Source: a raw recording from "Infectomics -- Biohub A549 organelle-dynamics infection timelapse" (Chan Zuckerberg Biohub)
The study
Live A549 human lung adenocarcinoma cells carrying fluorescent reporters are imaged in 3D over time on Mantis, a combined label-free and light-sheet microscope, to follow organelles with and without flavivirus infection. With this marker the archive holds 45 dengue fields (five wells) and 9 uninfected fields (one well).

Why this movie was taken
It is one field of the dengue set (MOI 5), not chosen for what it shows, so it may be uneventful. Left: fluorescence, green = TOMM20 (mitochondria), magenta = pAL40 (viral infection reporter). The record does not describe pAL40's design; from general knowledge, such flavivirus sensors are anchored in the endoplasmic reticulum and move into the nucleus once the viral protease cuts them. Right: label-free phase, same field, one plane. 67 frames, 30 min apart, about 4 to 37 h after infection (taking the archive's hours post perturbation as the first frame); 0.227 µm per pixel. Fluorescence is a projection that may miss part of the cells' depth, shown with gamma 0.7 and fixed contrast; the brightest parts can saturate. Bleaching, drift and focus are uncorrected. Fields of one well can overlap.

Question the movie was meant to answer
What happens to the reporter signal, the mitochondria and the cells' shape over this period, and does it differ between cells?

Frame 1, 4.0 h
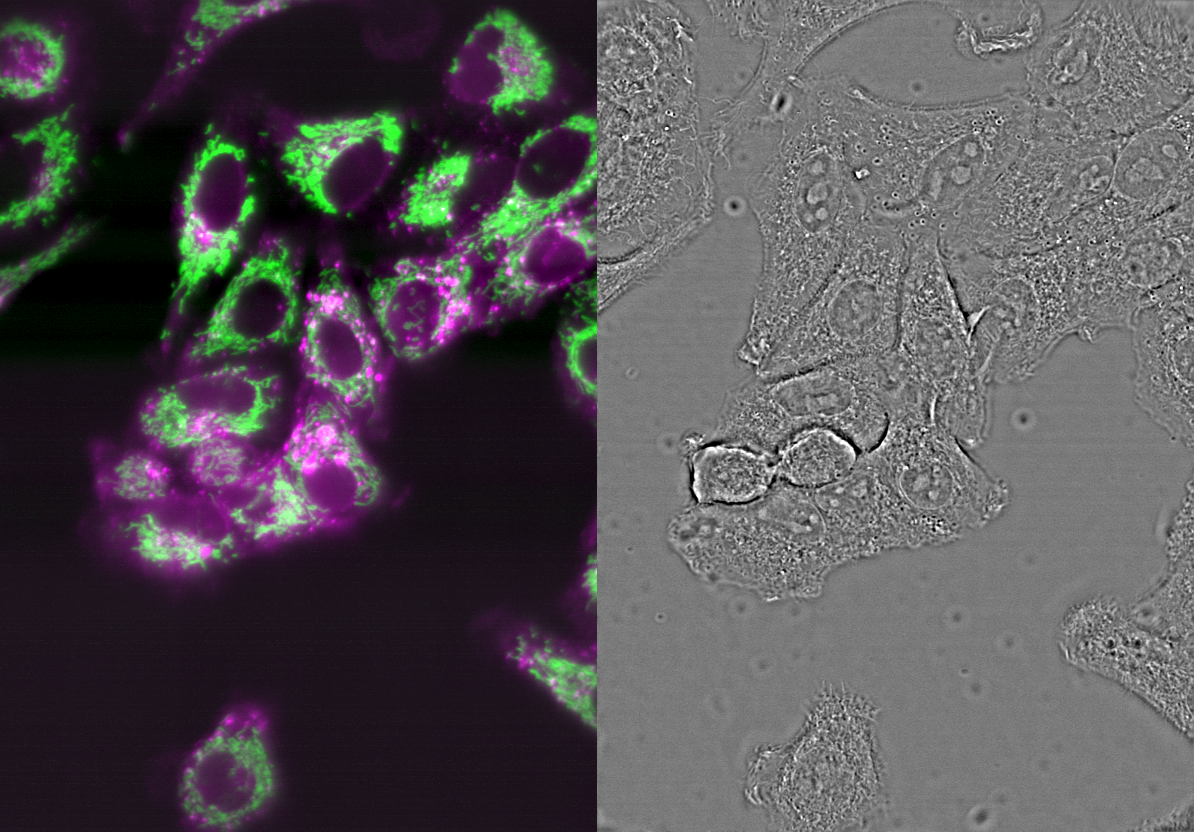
These A549 cells are lung epithelial tumour cells, growing as a flat, loosely joined island with open substrate around it. TOMM20, part of the import machinery in the outer mitochondrial membrane, marks a network that cells constantly remodel by fusion, fission and transport along microtubules. Dengue translates its polyprotein at the endoplasmic reticulum and cuts it with its own NS2B-NS3 protease. If pAL40 is a typical ER-anchored sensor, that protease should release it into the nucleus, so a rising nuclear signal would report viral translation in each cell.

At 4 h most cells look healthy: they are well spread, with clear nucleoli in phase and threadlike mitochondria gathered around the nucleus, densest in the upper cells. Two small, rounded, touching cells in the lower island are probably daughters of a recent division, so their shape need not mean damage.

pAL40 already differs between cells, with bright perinuclear puncta in some and little in others. The puncta may be reporter aggregates or lysosomal material. Several nuclei carry a weak, diffuse signal, but in other systems dengue protein is still scarce this early, so I take this as the baseline, including out-of-focus light, rather than evidence of infection.

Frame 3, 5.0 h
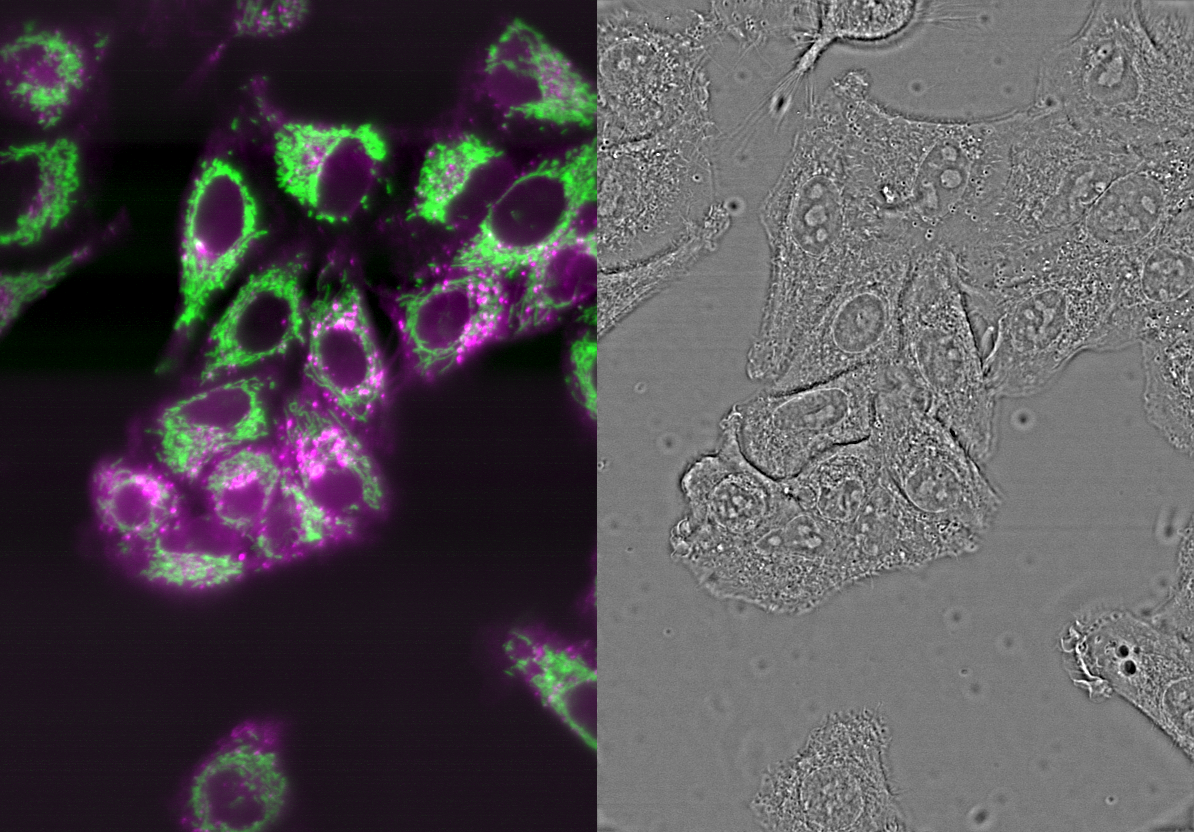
The two rounded cells in the lower island are flattening back into interphase, which supports reading them as daughters of a recent division. Their thick edges thin out within the hour, first in the cell deeper in the island, while nucleoli become distinct again and TOMM20 resolves from a compact haze into threads around each nucleus. pAL40 gathers into a bright patch beside each nucleus, probably as endomembranes regroup near the centrosome after mitosis. That redistribution needs no viral protease.

At the upper edge, a spread cell has pulled in its body by 5 h, leaving thin retraction fibres; it may be migrating or rounding for division. The cell at lower right ruffles its free margin, and round vacuoles enlarge behind it, perhaps macropinosomes.

Elsewhere mitochondria stay threadlike and only shuffle locally. No nucleus shows a sustained pAL40 rise, so there is still no sign of reporter cleavage.

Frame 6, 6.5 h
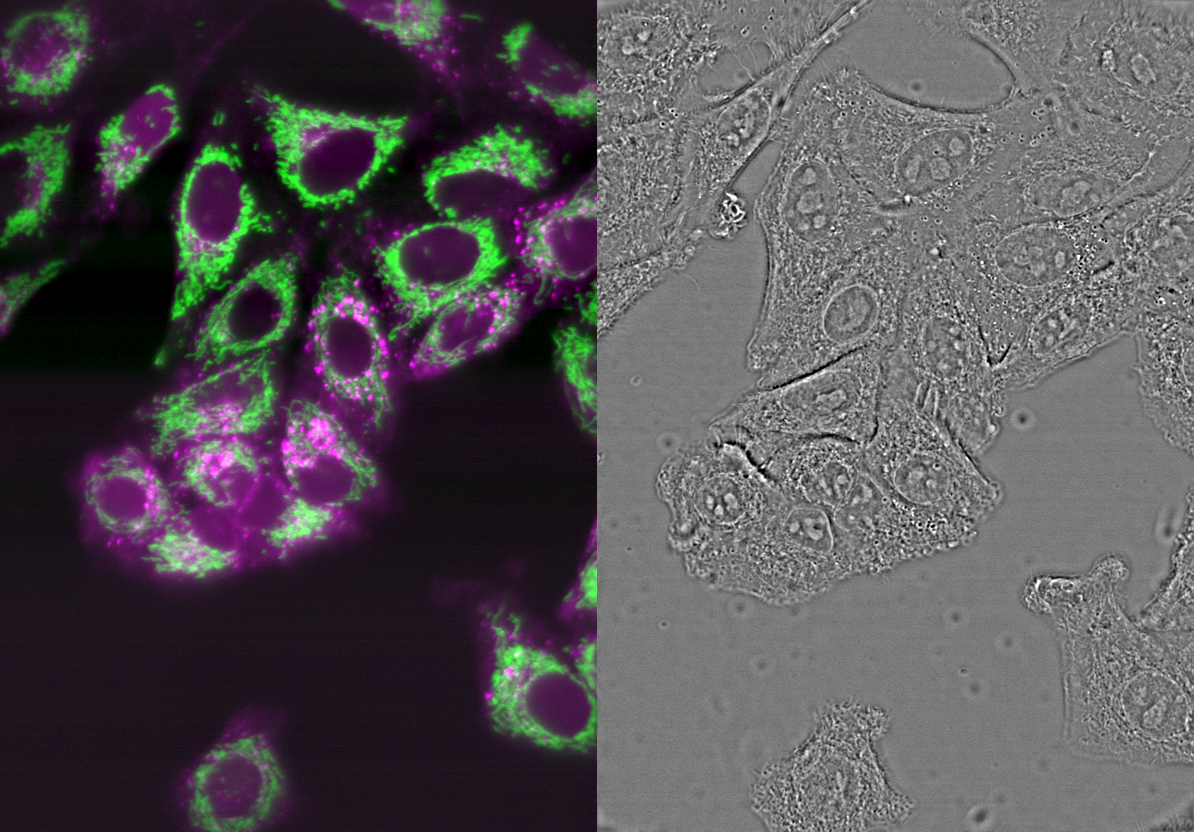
The island is in a phase of ordinary motility, with no sign yet of infection. The cell that had contracted at the upper edge was migrating, not rounding for division: by 5.5 h it is a spindle, and by 6.5 h it has moved into the gap between the island and its left-hand neighbours, its nucleus and nucleoli visible in phase. At lower right, the vacuoles have gone by 5.5 h, as expected if they were macropinosomes that shrank or fused with lysosomes, though they may have left the focal plane. That cell advances and pushes out a new ruffling lobe.

Both presumed daughters are now flat. The outer one's pAL40 patch loosens into puncta around the nucleus, while the deeper one keeps its cluster. In two neighbours the puncta grow rounder and more distinct, probably aggregates or lysosomes, yet their nuclei do not brighten. The migrating cell's nucleus looks somewhat brighter, but its narrow, thick body could explain that. Mitochondria remain threadlike, following the cells' changing shapes.

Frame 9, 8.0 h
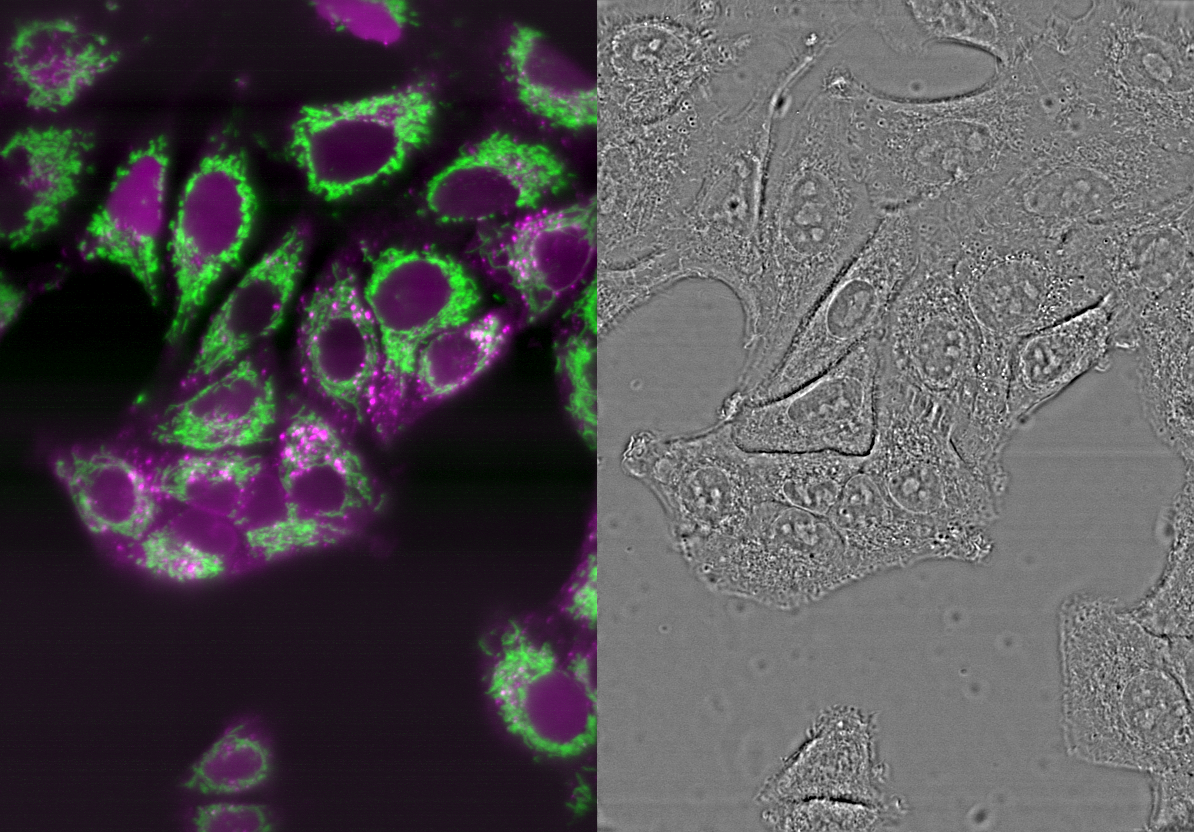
The isolated cell below the island divides. It pulls in its spread edges by 7 h, is a sphere tethered by retraction fibres at 7.5 h with TOMM20 forming a ring around a dim centre, as if the spindle and chromosomes excluded the mitochondria, and is two flattening daughters by 8 h. Each inherits mitochondria, and dengue exposure has not blocked mitosis here.

The migrating cell becomes the first candidate for reporter cleavage. Its nuclear pAL40 climbs steadily from 6 h and by 8 h is about twice that of most island neighbours, so cell shape alone is a weak explanation. A cell at the top edge also shows a bright nucleus. Protease release would fit: in U2OS cells carrying a similar ER-anchored sensor, dengue drove the reporter into nuclei from about 8 h after infection [PMC9640912]. Thickness could still add some signal, so persistence must decide.

Elsewhere nuclei stay dim, even where cytoplasmic puncta are abundant, so puncta do not predict nuclear signal so far. Mitochondria remain threadlike in both candidates' neighbours, while several island cells narrow and thicken through ordinary motility.

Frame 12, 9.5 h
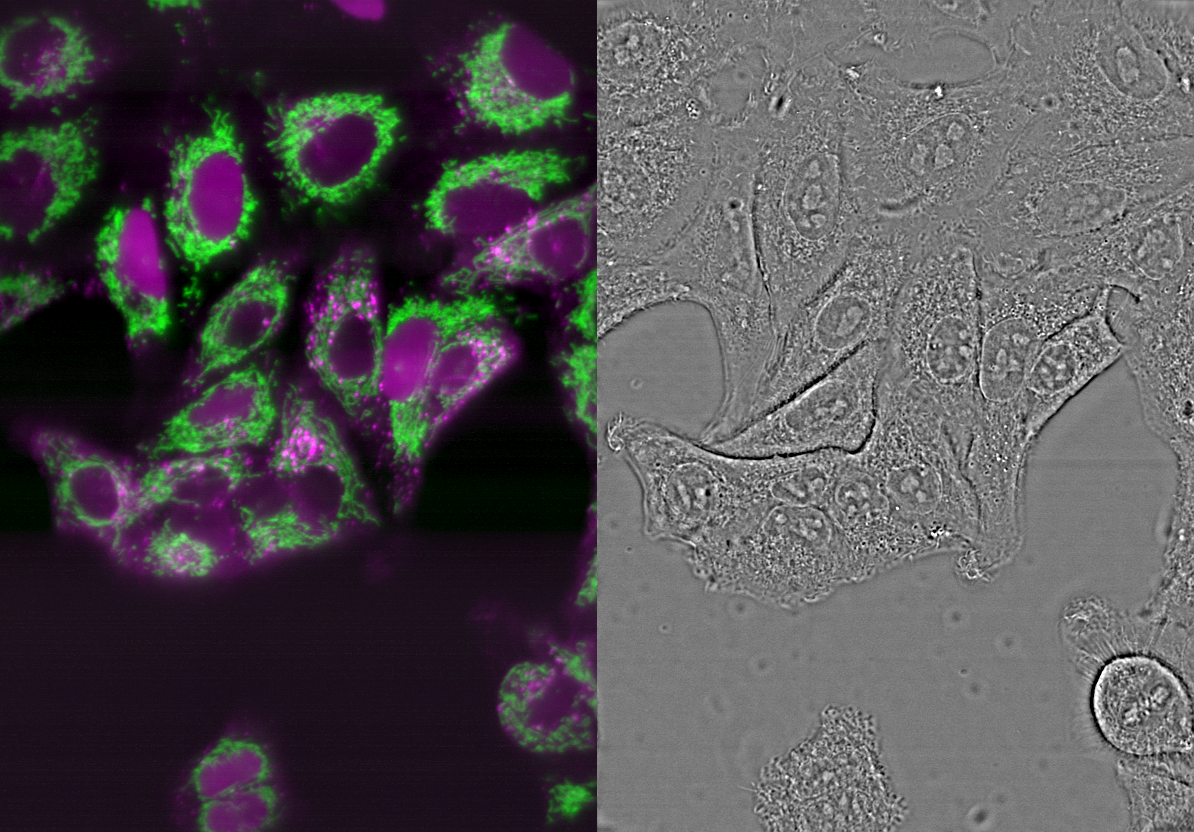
Nuclear pAL40 is now building up in several cells, which makes reporter cleavage more plausible. The migrating cell keeps its bright nucleus through 9.5 h, its oval neighbour brightens steadily, and an upper-island cell follows, most steeply from 9 h. Early viral protease activity would explain this, and in two uninfected fields of the same set almost no nucleus stands out above its cytoplasm at this time. The last nucleus also narrows as its cell is squeezed, so thickness may add to its signal. The punctum-rich cells beside it stay dim, so puncta still do not predict nuclear signal.

The lower-right cell enters mitosis between 9 and 9.5 h: it rounds up on retraction fibres, with chromosomes in bars suggesting metaphase or early anaphase. Its nuclear pAL40 disperses as mitochondria scatter around the cell, consistent with a soluble pool freed by nuclear envelope breakdown. Conversely, the isolated daughters' nuclei brighten as they spread, probably through post-mitotic re-import, so that rise alone need not mean new cleavage. Interphase mitochondria remain threadlike even around the bright nuclei.

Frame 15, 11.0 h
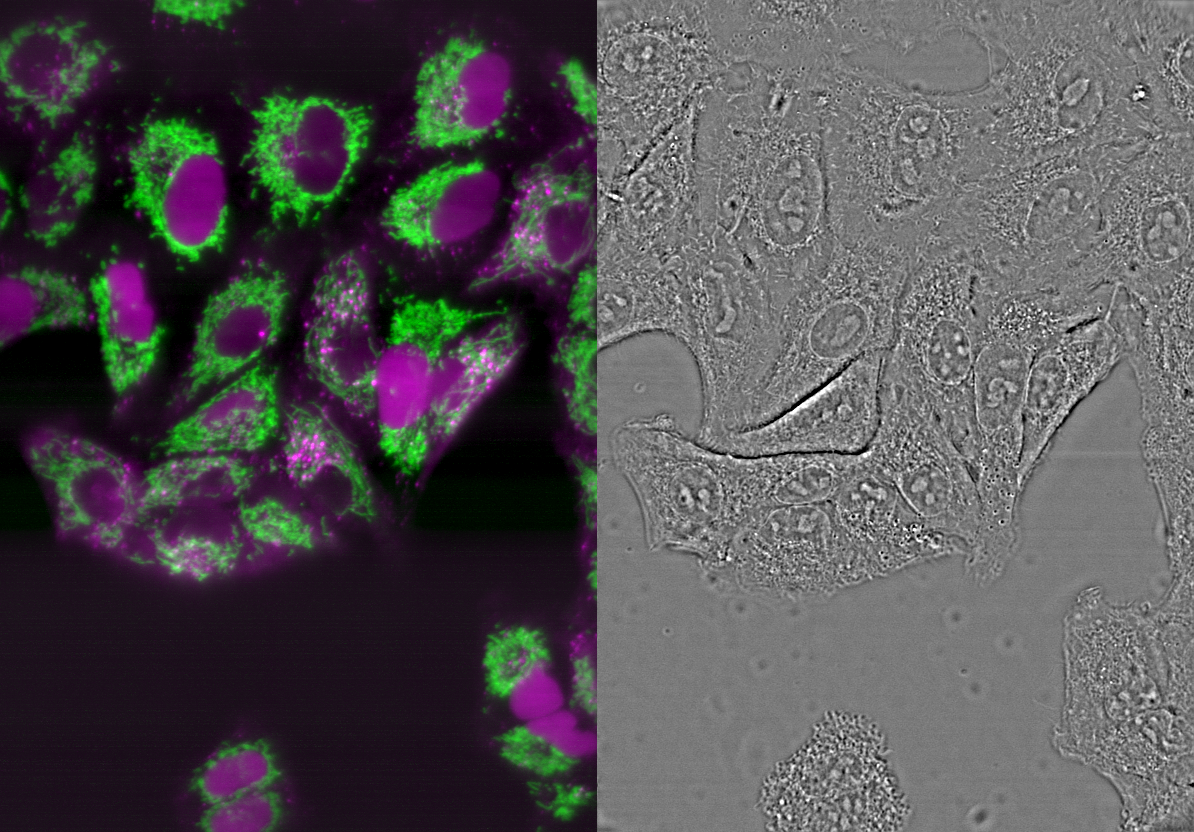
The lower-right cell completes division: two daughters are present by 10 h and flat by 10.5 h, with pAL40 refilling both nuclei intensely. The soluble pool released at mitosis has probably been re-imported, so its brightness says little about new cleavage. A left-edge cell also rounds at 10 h and respreads by 10.5 h, probably dividing, yet the visible nucleus stays dim. Mitosis alone therefore does not fill a nucleus; a nuclear-competent pool, perhaps cleaved reporter, seems necessary.

Nuclear pAL40 also rises steadily in a non-dividing upper-right cell. The squeezed upper-island cell stays bright as its nucleus broadens again, which weakens thickness as the explanation. The migrating cell's nucleus remains bright while becoming notched, probably through mechanical deformation.

Mitochondria gather to one side of several bright nuclei, but a dim-nucleus neighbour shows the same asymmetry, so motility or organelle positioning may explain it. They remain threadlike, without general fragmentation, and the punctum-rich cells' nuclei are still mostly dim.

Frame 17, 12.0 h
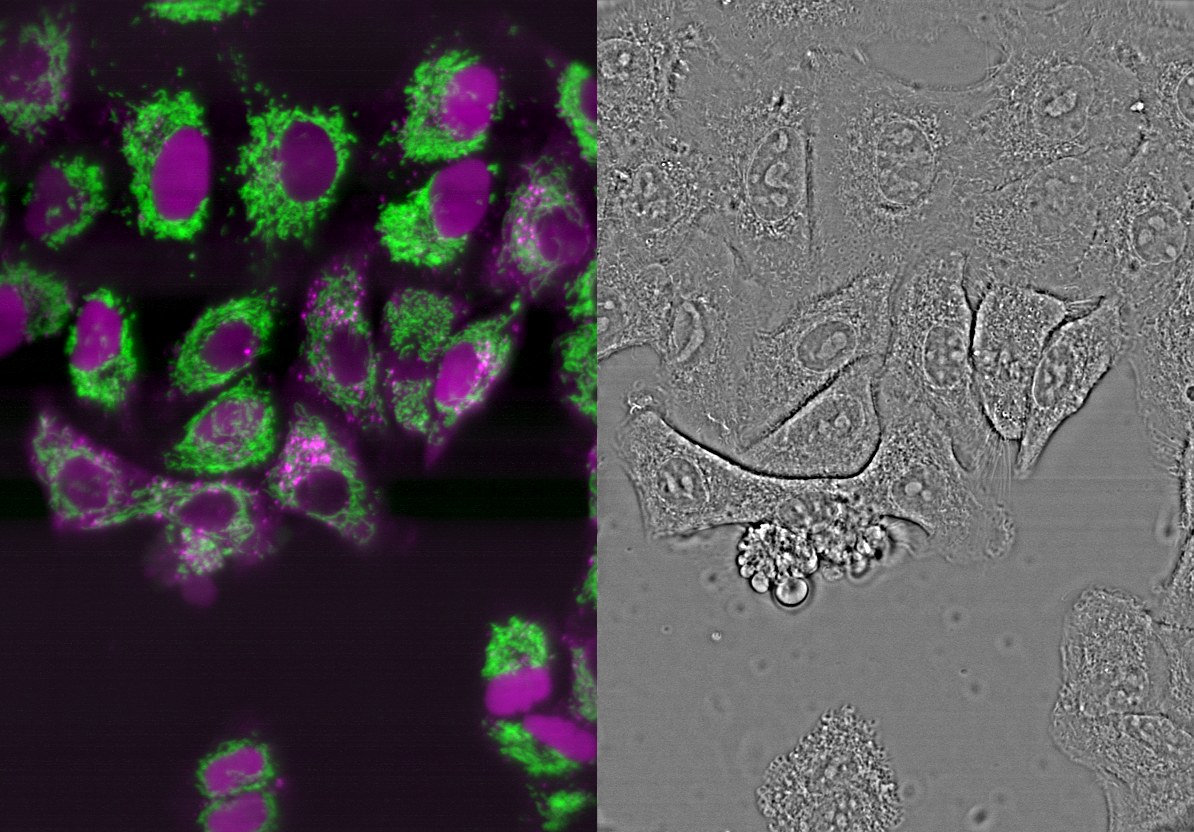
Two neighbouring cells at the island's free lower edge die. They are flat at 11 h, but by 11.5 h both have contracted into clusters of blebs, which persist at 12 h with little TOMM20 left in threads. Caspase-driven actomyosin contraction, as in apoptosis, would fit this speed. Neither cell showed strong nuclear pAL40 beforehand, so infection, stress or another cause remains possible.

The squeezed upper-island cell probably enters mitosis. By 12 h it retracts onto fibres and its nucleus disappears in phase. Its bright nuclear pAL40 disperses, while mitochondria lie in masses on either side of a TOMM20-poor centre. Nuclear envelope breakdown would release the reporter; leakage from a dying cell is the alternative, and refilling daughters would decide it.

The narrow cell on its right now has a bright nucleus despite many puncta, so puncta and nuclear signal are not exclusive, although its thickness may contribute. The large upper-centre nucleus brightens modestly. Mitochondria in most other cells remain threadlike.

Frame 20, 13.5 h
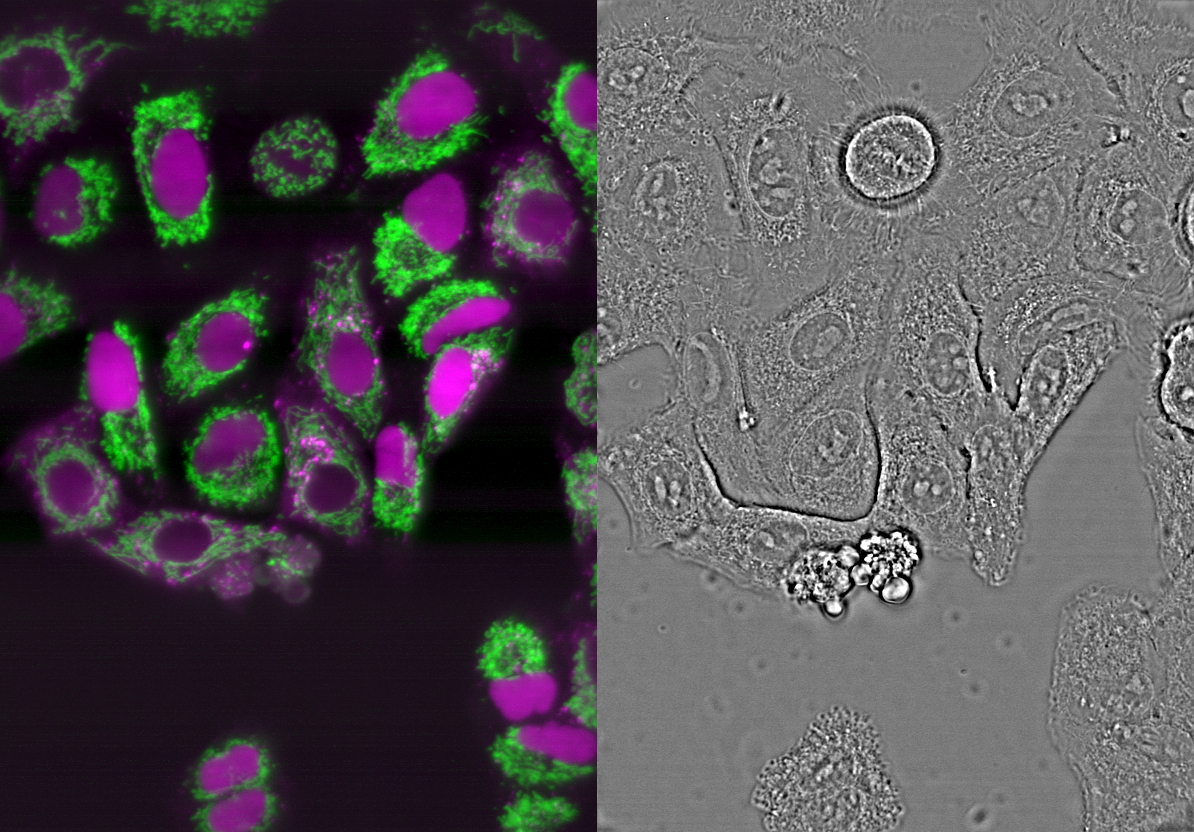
The squeezed upper-island cell was in mitosis, not dying: by 12.5 h it has become two daughters whose nuclei are already refilling with pAL40, and both are bright by 13 h. That speed fits re-import of a pool released at nuclear envelope breakdown. The lower daughter then moves down to the island's free edge by 13.5 h, while its sister flattens in place.

The large upper-centre cell follows, flat at 13 h and a sphere on retraction fibres at 13.5 h. Its nuclear pAL40 disperses, and TOMM20 breaks into short, scattered pieces, probably the mitotic fission that CDK1 and Drp1 drive in other cells rather than viral damage.

Without dividing, the narrow punctum-rich cell's nucleus becomes the brightest in the field, which makes reporter cleavage likelier there, though its thickness still contributes. Its punctum-rich neighbours remain far dimmer, so cells are diverging. The two dead cells tighten into compact, blebbed bodies, but the living cell beside them spreads and keeps threadlike mitochondria.

